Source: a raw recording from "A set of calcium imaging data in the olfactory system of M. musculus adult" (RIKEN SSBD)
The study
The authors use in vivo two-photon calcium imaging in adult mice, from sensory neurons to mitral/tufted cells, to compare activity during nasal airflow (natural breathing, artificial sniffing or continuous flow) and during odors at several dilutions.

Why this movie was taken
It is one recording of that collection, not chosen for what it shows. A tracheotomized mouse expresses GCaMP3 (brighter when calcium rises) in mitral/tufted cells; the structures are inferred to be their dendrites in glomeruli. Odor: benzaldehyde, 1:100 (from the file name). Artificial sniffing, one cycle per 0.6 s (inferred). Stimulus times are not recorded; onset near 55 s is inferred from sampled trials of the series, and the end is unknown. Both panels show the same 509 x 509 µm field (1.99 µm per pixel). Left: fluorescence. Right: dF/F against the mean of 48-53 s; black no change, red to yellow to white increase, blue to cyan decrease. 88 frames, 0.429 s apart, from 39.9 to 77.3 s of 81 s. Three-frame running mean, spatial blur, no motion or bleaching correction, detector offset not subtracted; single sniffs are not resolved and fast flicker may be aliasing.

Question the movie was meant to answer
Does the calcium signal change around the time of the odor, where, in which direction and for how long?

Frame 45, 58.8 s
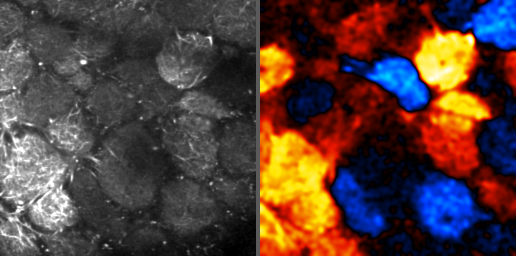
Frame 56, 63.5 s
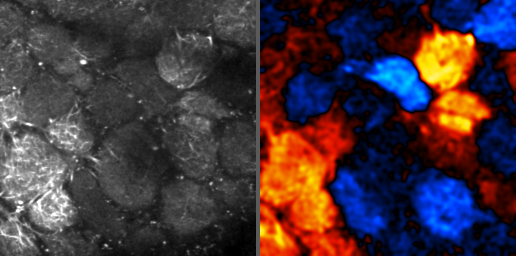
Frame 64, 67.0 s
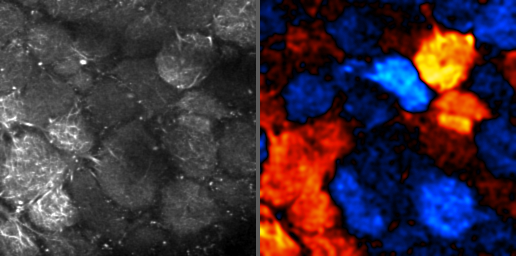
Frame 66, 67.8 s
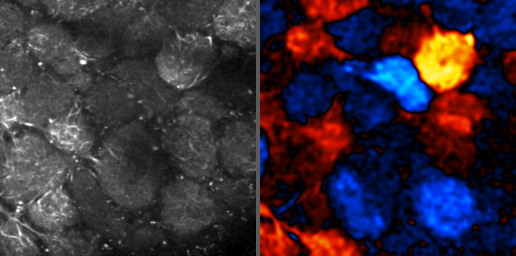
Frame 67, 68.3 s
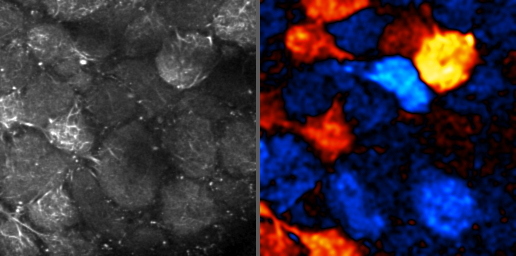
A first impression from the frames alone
One dendrite-like process is active twice while the rest of its glomerulus is not. Seen: a thin curved process stays raised at 60.1-61.0 s while the surrounding round glomerulus has fallen to about baseline. It is lost at 62.3-67.4 s as the glomerulus goes slightly negative. A thin raised line of the same shape and place returns at 68.7-69.6 s, just after the probable odor offset, and is gone by 70.9 s. The earlier notes reported only the first episode. Inference: this may be the dendrite of one mitral, tufted or external tufted cell that fires longer than its glomerular partners and also fires at offset, so cells sharing one receptor input would give different outputs. Alternatives: a dendrite of a cell from another glomerulus passing through, or a small focal shift of a bright fiber, although no matching negative line is evident alongside it.

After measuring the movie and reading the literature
One dendrite-like branch brightens twice in quiet surroundings
In one mouse smelling benzaldehyde, a single thin branch inside an otherwise quiet odor-processing unit brightens for about two seconds late in the odor and again two to four seconds after the odor seems to end, in all three recordings, so part of that unit follows its own timetable, though which cell owns the branch is unknown.

First, what is missing: no z-stack, electrophysiology, blank, other odor duration or second animal. Parent cell, spiking, odor dependence and mechanism are therefore untested.

A glomerulus gathers sensory axons carrying one receptor and the dendrites of the few mitral and tufted cells that read them. It is often treated as one unit. In this field one thin process inside a round glomerulus does not follow the rest.

At odor onset process and glomerulus brighten alike. The glomerulus returns to or below its earlier level. The process dips, brightens again 5.4-7.4 s after onset, dims, and brightens once more 2.1-3.6 s after the inferred offset. This happened in 6 of 6 events over three trials, by 24-44% over flanking times. Of the whole field, only 55 pixels share both events in every trial, and all lie on this line; false event times give none. Landmarks and drift rule out motion or focus as the main cause. Frame averaging can broaden the events but not make them.

Some measurements limit the claim. Against pre-odor brightness, the line is clearly higher in both events only in trial 3; in trial 1 it merely returns to about that level. Escape from suppression is as possible as a burst. In trial 1 the surround also rises 5-7%, so the glomerulus is quiet rather than silent. A faint continuation beyond the rim in two trials leaves a crossing process possible, and evidence that the cell belongs here is weak.

The first reader's observation stands. The interpretation holds in part. Event 1 is a re-activation, not prolonged firing. An offset response is unproven: in trial 1 the odor came slightly earlier but both events came over a second later, while intervals stayed 8.2-8.7 s. Three trials cannot decide. A free-running rhythm is unlikely.

Most simply this is one mitral or tufted dendrite with its own timetable (0.55). The nearest paper opened, PMC6597857, already shows sister tufted cells of one glomerulus with different inhalation-linked timing; PMC3578271 shows single-cell offset responses. What is left is one example, not found in print, of re-activation seconds into a steady odor and again afterwards. The source paper could not be opened. Varying odor duration and tracing the process to its soma would decide.

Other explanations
1) Dendrite of a cell of another glomerulus, or a crossing process (0.3). For: faint continuation past the rim in 2 of 3 trials. Against: fork here; no other region in the plane shares the events in 3 of 3 trials, though the parent tuft could lie out of plane.
2) Another labelled cell type, such as an external tufted cell or interneuron (about 0.15). The record states mitral/tufted but marks the structure as inferred and gives no genotype.
3) Motion or focus (0.02): stable landmarks, gradual drift, 6 of 6 events.
4) Scaling or out-of-focus light (0.01): resolved thin line in raw gray.
5) What event 2 is locked to. Offset: delays 2.2, 2.1, 3.6 s. Fixed interval after event 1: 8.7, 8.2, 8.3 s. In trial 1 odor onset and offset come 0.40 and 0.25 s earlier than in trial 3, yet its events come 1.6 and 1.1 s later. This speaks against tight offset locking, but n=3 cannot decide.
6) Free-running rhythm (0.1): no comparable event before odor in 3 of 3 trials, and in trial 2 the expected third rise is missing.
7) Escape from suppression rather than excitation: open, see above.

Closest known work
NEAREST: PMC6597857 (opened in passages): two-photon GCaMP6f with artificial inhalation; sister superficial tufted cells of one glomerulus differ in onset, rise time and duration. Same: different dynamics among cells of one glomerulus. Left as new: a seconds-long delayed re-activation of one process during steady odor, and a second one after it.
PMC3578271 (opened in passages): single juxtaglomerular cells with OFF calcium responses, proven by varying odor duration. Differs: ON and OFF in separate example cells; somata; that test is missing here.
PMC5890244 (opened in passages): sister M72 mitral/tufted cells respond diversely; analysis limited to the first sniff.
PMC13066794 (opened in passages): mouse glomerular ON and OFF responses anticorrelated; dendrites pooled per glomerulus as correlated sisters, which would hide this process.
PMC8059884 (opened in passages): glutamate and calcium of one glomerulus correspond closely; slow and biphasic glomerular patterns.

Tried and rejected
Motion, focus and frame artefacts. In-plane neighbor as source: none. Propagation along the line: none resolvable. Free-running rhythm: not supported. Separating line from glomerulus at onset: not possible. Global search for other independent fine structures: mostly bright-glomerulus edges, uninformative, so how common this is remains unknown. Withdrawn from my first draft: 'flanks flat' and 'silent glomerulus', because trial 1 surround rises 5-7%; and the half-width of 1.24 s in a check, replaced by a check. PROCESSING: the 3-frame mean and blur can widen events and line by a little, but cannot create six brightenings confined to one line; the excerpt (39.9-77.3 s of 81 s) hides any later event, including most of a predicted third one; single-plane imaging hides the parent.

